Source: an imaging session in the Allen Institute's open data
# Motor cortex cells that pause for licking, around a conditioned neuron that hardly took part

This experiment was built around one neuron, whose activity was meant to bring a thirsty mouse its water. That neuron stayed nearly quiet, and the water came anyway. The clearest signal in the surrounding cortex was a loss of activity. Five of the 31 recorded cells were active for long stretches and dropped abruptly when the mouse began to lick, whether or not there was anything to drink. Four of them rose and fell together even before the task began. The fifth switched on and off for minutes at a time, roughly in step with how much the mouse was licking.

Watching only for bursts would miss this part of the circuit. For these cells, ongoing activity is the background and an action appears as a gap in it.

## The circuit and the experiment

Layer 2/3 of primary motor cortex combines sensory and long-range input and passes it to the deeper neurons that project to the brainstem and spinal cord. Its activity can be changed by reward. In the published version of this task, mice raised the activity of a single chosen neuron within tens of trials, while most of its neighbours changed little (Daie and colleagues, 2026, bioRxiv preprint).

Here, 31 hand-picked cells were imaged 150 µm below the surface, 58 times a second, in a four-month-old female mouse. Its breeding suggests excitatory neurons carrying the calcium sensor jGCaMP8s, but its recorded genotype lacks the sensor, so neither point is confirmed. Water restriction had begun five days earlier, so the mouse was probably early in training.

After 1.7 minutes of recording at rest, the task ran for 22 minutes. Each trial began with a sound cue. Whenever the fluorescence of the conditioned neuron exceeded a threshold, a spout advanced along a 7 mm track. If it arrived within 10 s, a fresh contact within the next 2 s released water. The spout later withdrew for the next trial. Of 104 trials, 73 were rewarded, 18 timed out, and 13 ended with the spout arriving but no fresh contact. In ten of those 13 the mouse was already touching it. The mouse usually met the spout on its way in, licking in the last 1.5 s before 72 of the 86 arrivals.

Two cautions apply throughout. "Licking" means contact with the spout, so licks that fell short went unseen. Contacts longer than half a second, possibly a paw or a bridge of water, made up 70% of contact time. The plane of focus also wandered, so a cell counts as responsive only if its response beat time-shifted controls both before and after allowing for focus and the brightness shared across the field. Percentages are changes in fluorescence relative to a cell's usual level, not firing rates.

## Five cells with sustained activity pause when licking starts

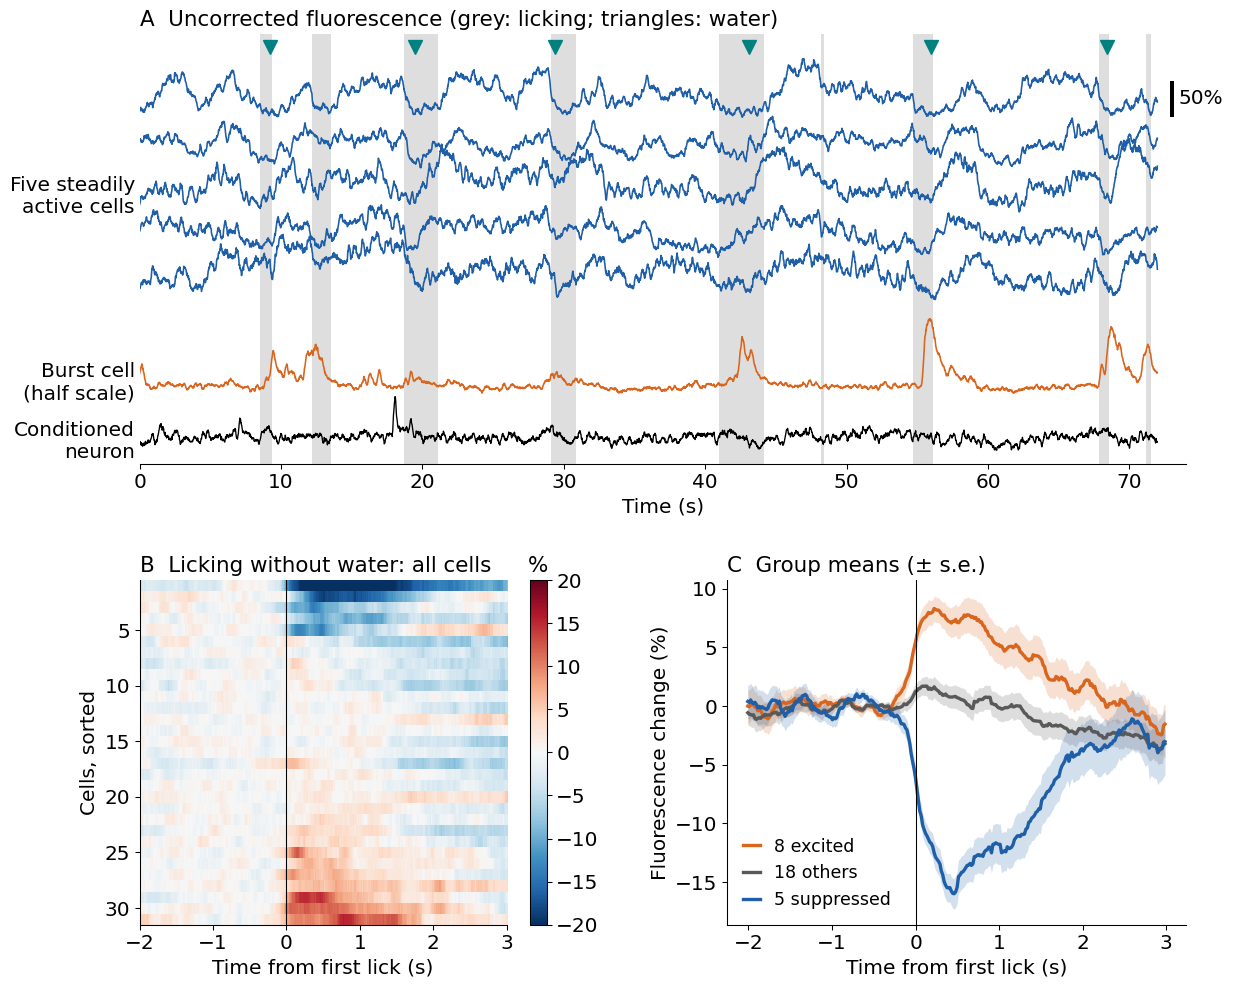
Many cells in this field gave brief calcium transients from a flat baseline. The five blue cells in panel A behaved differently. Their fluorescence rolled up and down over seconds, as expected from sustained firing, and they were five of the seven most variable cells in the sample. Such firing is also common in inhibitory interneurons, which these could be.

Their relation to licking is clearest in dry bouts, away from any reward or spout withdrawal (panels B and C). In the second after first contact, the five cells dimmed by 8 to 24%. Their average fell in 40 of the 42 dry bouts that could be measured. Eight other cells brightened, and the remaining 18 changed by less than 1% on average. All five also fell in bouts that began with brief, lick-like contacts, and when the spout was standing still.

The fall was quick. All five were halfway down between about the moment of contact and 0.2 s later. The two most strongly suppressed cells made most of their descent in about 0.3 s. Isolated transients in neighbouring cells took about 0.15 s to decay by half, so this is roughly the speed expected if firing dropped all at once and the sensor faded behind it. Recovery was slower and differed between cells, reaching halfway from 0.7 s to 2 s or more after the first contact.

Across all bouts, longer ones gave deeper pauses. The two strongest cells fell by about 10% for a single contact and about 20% for four or more. Licking and the other task events predicted 21% and 27% of these two cells' fluctuations in held-out trials, the highest values in the field. For the other three the figure was 13% or less.

Movement of the brain is the obvious rival, and the wandering focus provided a test, because it showed how each cell responds to a change in depth. That sensitivity was a poor guide to a cell's response to dry licking (correlation 0.23 across cells). In 20 dry bouts during which the unresponsive cells stayed flat, the five still fell by 9 to 23%.

Movement is known to suppress some motor cortex neurons while exciting others. In layer 5B, the suppressed cells fire less because their membrane potential fluctuates less and so reaches threshold less often (Schiemann and colleagues, 2015, Cell Reports). A similar loss of drive could be at work here, as could local inhibition recruited by the movement. My guess is that these cells accompany a held posture or a state of waiting, which licking interrupts.

## The excited cells do not need water

The eight excited cells brightened by 3 to 11% during dry licking. As a group they began to rise just before the first contact, at about the time the suppressed cells began to fall. A command to move, or sensation from the movement or the approaching spout, could produce that timing. The recorded contact cannot be the whole cause.

One of the eight, the burst cell in panel A, looked like a reward detector. It rose by more than 30% around 51 of the 73 rewards, with a median peak of 77% on those occasions. It did so in only 9 of 104 comparable periods early in the trial.

Yet it usually started before there was any water. On the 56 rewarded trials in which the mouse was already licking, the cell was about 22% above its usual level just before delivery. On the other 17 it had not yet risen. It also burst in 14 of 46 dry bouts, less than half as often as around rewards. Water may well add something: the response averaged 16% on collected arrivals and 4% on uncollected ones, a borderline difference once focus was allowed for (p = 0.02 to 0.12, depending on the measure). The cell could be driven by the effort to reach a nearby spout, or by the expectation of water.

The pause did not need water either. The two most suppressed cells fell at least as far on uncollected arrivals as on rewarded ones.

## Four of the pausing cells were coupled before the task

The five suppressed cells fluctuated together. With the field's shared brightness removed, their average pairwise correlation was 0.44, against about zero for a typical pair. Recorded licking was not the only thing binding them: more than 2.5 s from any contact, the correlation was still 0.38.

Four of the five were already coupled at rest, with an average correlation of 0.49, close to their 0.53 during the task. The fifth, the switching cell described below, was not coupled to them at rest. The cells differed in their recovery times and in how they changed with focus, so they are unlikely to be repeated measurements of one neuron.

That day's training therefore did not create the group. Shared input or connections among the cells could hold it together. So could a shared relation to movements that were not measured.

One simple circuit is poorly supported. If the excited and suppressed cells were two teams continually inhibiting each other, they should fluctuate in opposition. Their average correlation was only −0.09 during the task and +0.02 at rest. They look more like separate targets of a signal that arrives with movement.

## One cell switches on and off for minutes, and two others follow

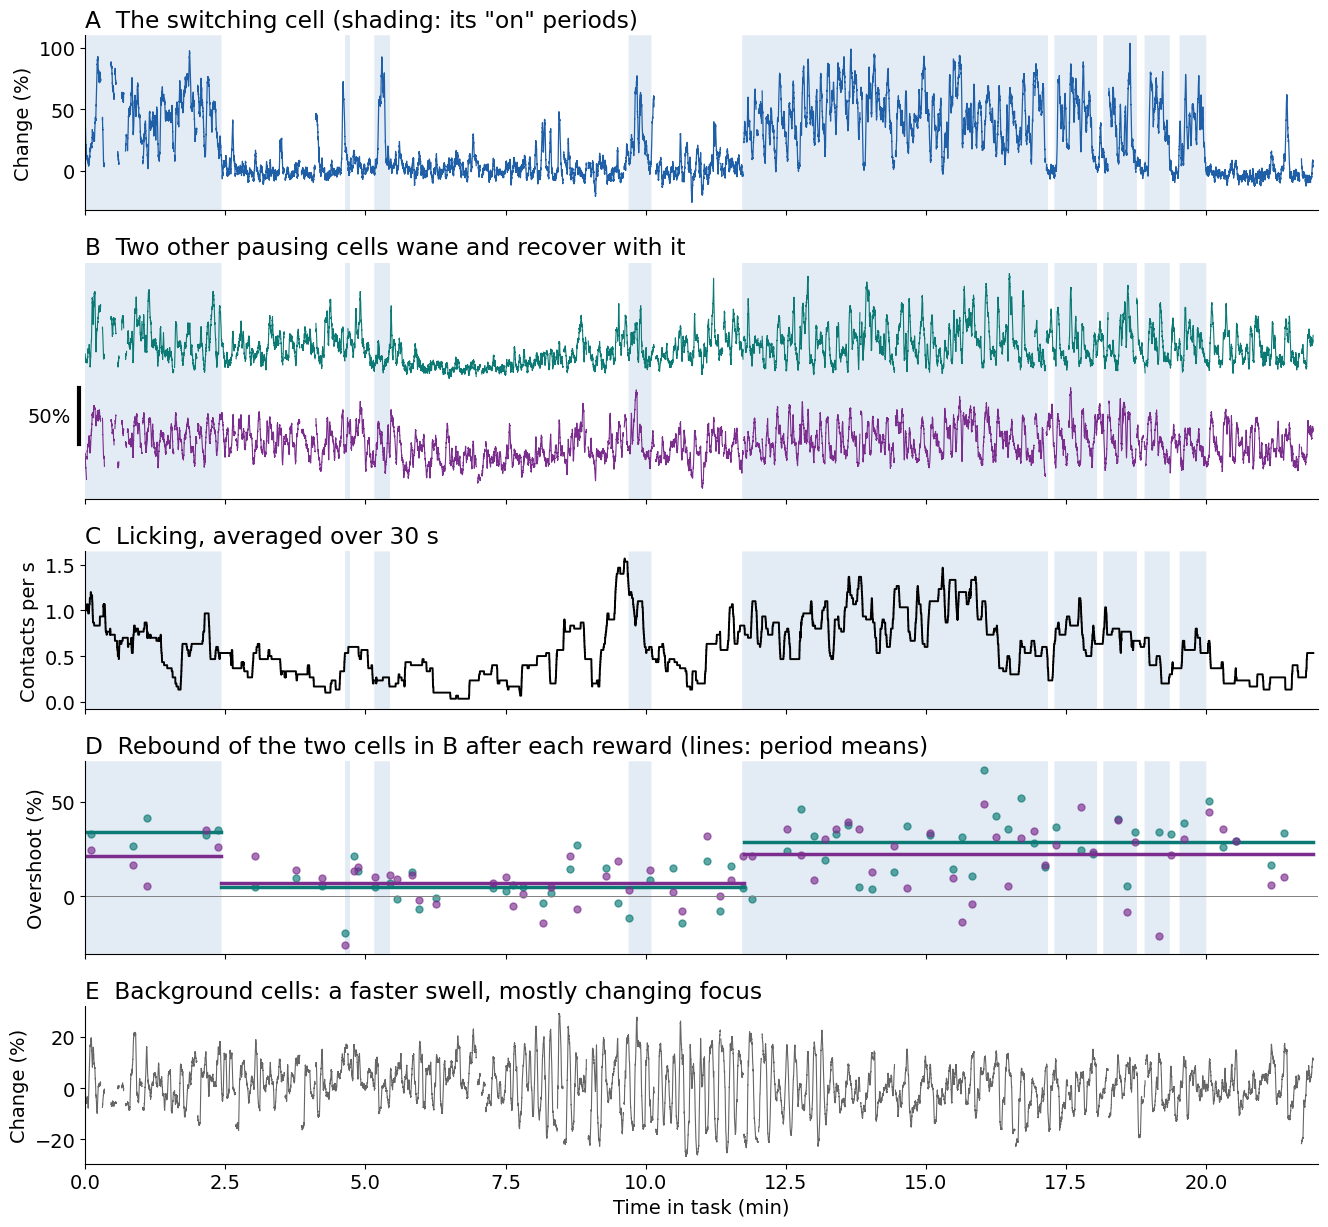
One member of the suppressed group had two distinct modes (panel A). It was active for the first 2.4 minutes, mostly quiet for the next nine, and then active again, with short breaks, until minute 20. It spent half the session on, averaging 42% above its quiet level, and its longest on period lasted 5.4 minutes. Two other pausing cells waned and recovered more gradually (panel B), their half-minute averages correlating with its own at about 0.6.

The mouse licked nearly twice as often while the cell was on, mainly in longer bouts: 0.70 contacts per second, against 0.38 (panel C; p = 0.003 against time-shifted controls, but weaker with stricter definitions of "on"). Reward rate was the same in the two modes, at 3.4 and 3.3 per minute. Background brightness differed by less than 2%, and the cell went on switching late in the session, when the image had stopped drifting sideways.

This cell thus had opposite relations to licking on two timescales. Over minutes, it was active when the mouse licked more. Over a second, a bout pushed it down, by 15% when it was on and by only 2% when it was off and had little activity to lose. Its two companions likewise fell by 12 to 14% while it was on, and by 5% or less while it was off. Only the two strongest cells paused deeply in both modes, by 14 to 25%. The broad pattern of lick responses across all 31 cells nevertheless held, correlating at 0.90 to 0.95 between thirds of the session.

Two cells outside the group had shorter plateaus, lasting up to 32 and 46 s and covering about a quarter of the session each. Their episodes were unrelated to lick rate and not reliably related to each other or to the switching cell, so a single arousal signal is unlikely to explain them all. The switching cell and its companions might follow engagement or a maintained position of the body. Both ideas are guesses, and the link to licking rests on only a few long episodes.

## A rebound after the pause fades and returns

The two companions were the quickest to recover from a pause, and they overshot their earlier level 1.5 to 3 s after reward (panel D). The overshoot was there from the start, at 34% and 22% over the five measurable rewards of the first 2.4 minutes. It shrank to 5% and 7% during the switching cell's long quiet spell, then returned to 29% and 22%.

That course suggests a changing state more than learning. Rewarded bouts of licking followed the same course, typically lasting 3.5, 1.3 and 3.0 s in the three periods. The middle period also held the easiest trials and the least stable image, so the cause cannot be isolated.

The rebound did not need water, since it also followed late timeouts, at 18% and 16%. Nor did it wait for contact with the spout to end. It may accompany a later phase of the attempt to drink, after the initial reach.

## Cells respond to the departing spout, but not detectably to the cue

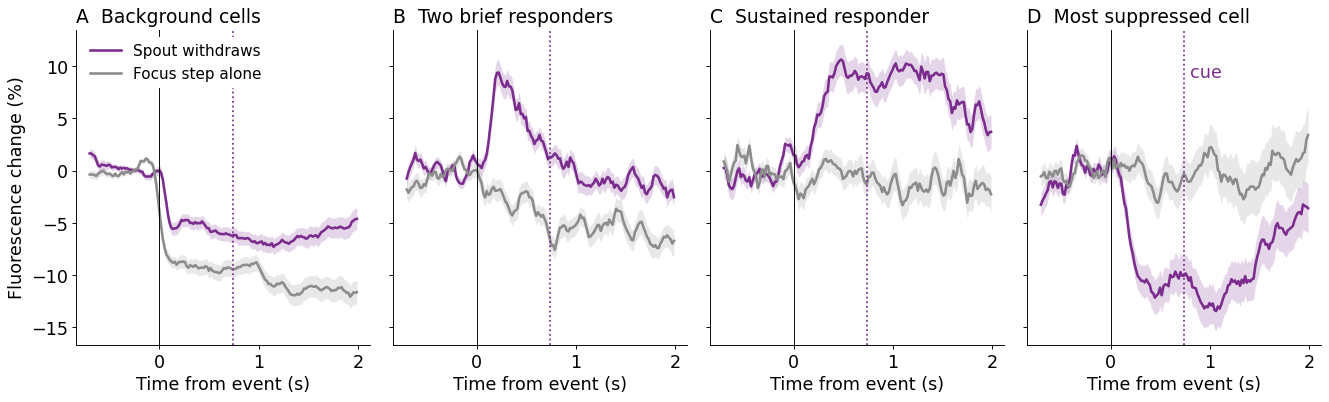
The spout's withdrawal excited three cells by 9 to 11%, and they reached half their peak in 0.12 to 0.22 s. Two responded briefly, falling back to half within 0.7 s (panel B). The third, which was also excited by licking, stayed up for nearly 2 s (panel C). The cell most suppressed by licking fell here too, by 13% (panel D). All four responses remained in the 63 withdrawals with no contact within a second, and focus steps alone did not reproduce them.

So the pause is not specific to licking, at least in its strongest example. The same cell drops when the mouse goes for the spout and when the spout is pulled away.

Withdrawal also dimmed the background, a reference set of mostly quiet cells, by 5 to 6% within a tenth of a second (panel A). The pattern of this dimming across cells matched a change in depth (correlation 0.77), even when it fell between the microscope's own adjustments. The brain probably shifted as the mouse braced or let go. The neural responses could reflect that postural reaction, or the touch and sound of the moving spout.

The cue followed about 0.75 s later and reliably excited no cell. Daie and colleagues found many neurons modulated after the cue in much larger samples. In this small sample the trial effectively began when the spout left, although responses to withdrawal could have masked a weak response to the sound.

## The conditioned neuron was close to a bystander

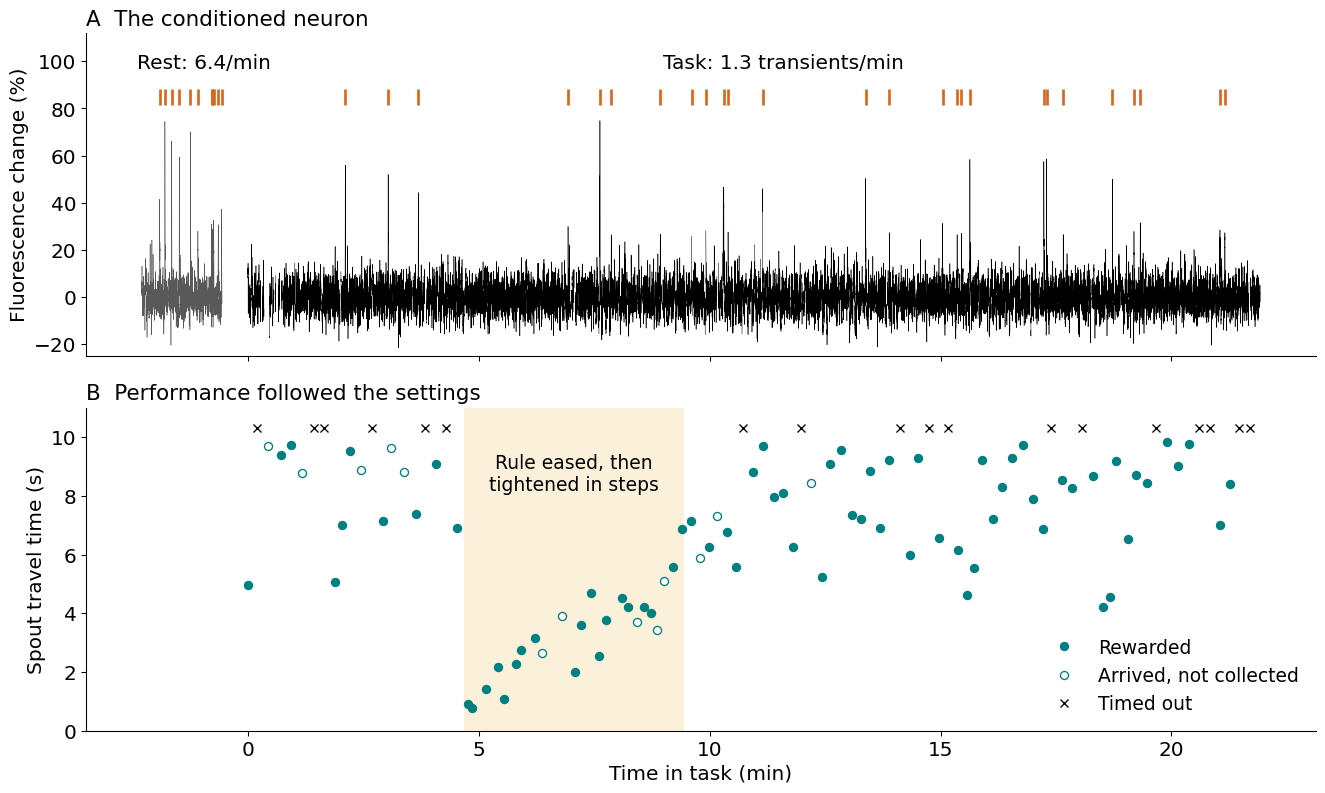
The conditioned neuron produced 11 clear transients, rises of more than 25%, during the short rest recording. It produced only 26 in the whole task. Its rate fell from 6.4 to 1.3 per minute and was equally low when the focus was good. It showed little sign of recovery, with 11 transients in the first half and 15 in the second. The task may have suppressed it, or it may have been chosen during an unusually active spell.

Its transients helped when they came. All 16 trials containing one were rewarded. But 70 of the 86 arrivals happened without one, and the moments around transients supplied just 5% of the signal that moved the spout. Counting much smaller events raised that share only to 16%.

The rest came from the baseline. The threshold initially sat near the cell's median brightness and was later lowered, so that first half and then three quarters of all images exceeded it. Measurement noise, background light and any spikes too small to resolve were enough to push the spout along.

Performance accordingly followed the experimenter's settings (panel B). Median travel time, counting timeouts as 10 s, was 9.4 s over the first 21 trials. It dropped to about 1 s when the rule was eased and climbed as the rule was tightened. Over the last 60 trials, with the settings fixed, it lengthened from 7.6 to 8.7 s. The spout arrived on 80% of those trials, and the same control signal started at random moments would have brought it in on 76%.

There is no evidence that this neuron was conditioned. The probable reason is that reward barely depended on it. A learning rule that strengthens the activity preceding reward has little to work on when most rewards follow no distinct event in the cell. The mouse did collect on more arrivals in the second half, 40 of 41 against 33 of 45. But most early failures were contacts begun just too soon, so even this need not be learning.

## Much of the apparent population response is optical

Taken at face value, 22 of the 31 cells brightened around reward. Only nine did so after the controls. The background swelled and faded by about 15% in either direction, roughly every 10 s and most strongly in mid-session (panel E of the second figure). This swell tracked the microscope's estimate of depth, with a correlation of −0.75. It contained abrupt steps locked to the once-a-second focus updates, which suggests that the automatic correction was overshooting.

The task can tie such a swell to its own trials, because a brighter image drives the spout faster and the next trial tends to wait for a dim one. Shifts of posture probably added to it. Some real shared activity may have been discarded along with the swell, so nine is a cautious count.

In all, 17 cells had a response that could be trusted. The other 14, including the conditioned neuron, showed none that could be separated from focus, and task events predicted less than 5% of their fluctuations. They were not all silent: four of them gave two to six clear transients a minute.

In this one mouse, then, the strongest organisation in the sampled cells concerned when the animal acted and when it held off. A small group with sustained activity, most of it already coupled at rest, gave way when licking began while other cells came on. Whether the pause helps release the movement or merely reports it would take a manipulation of those cells to decide.

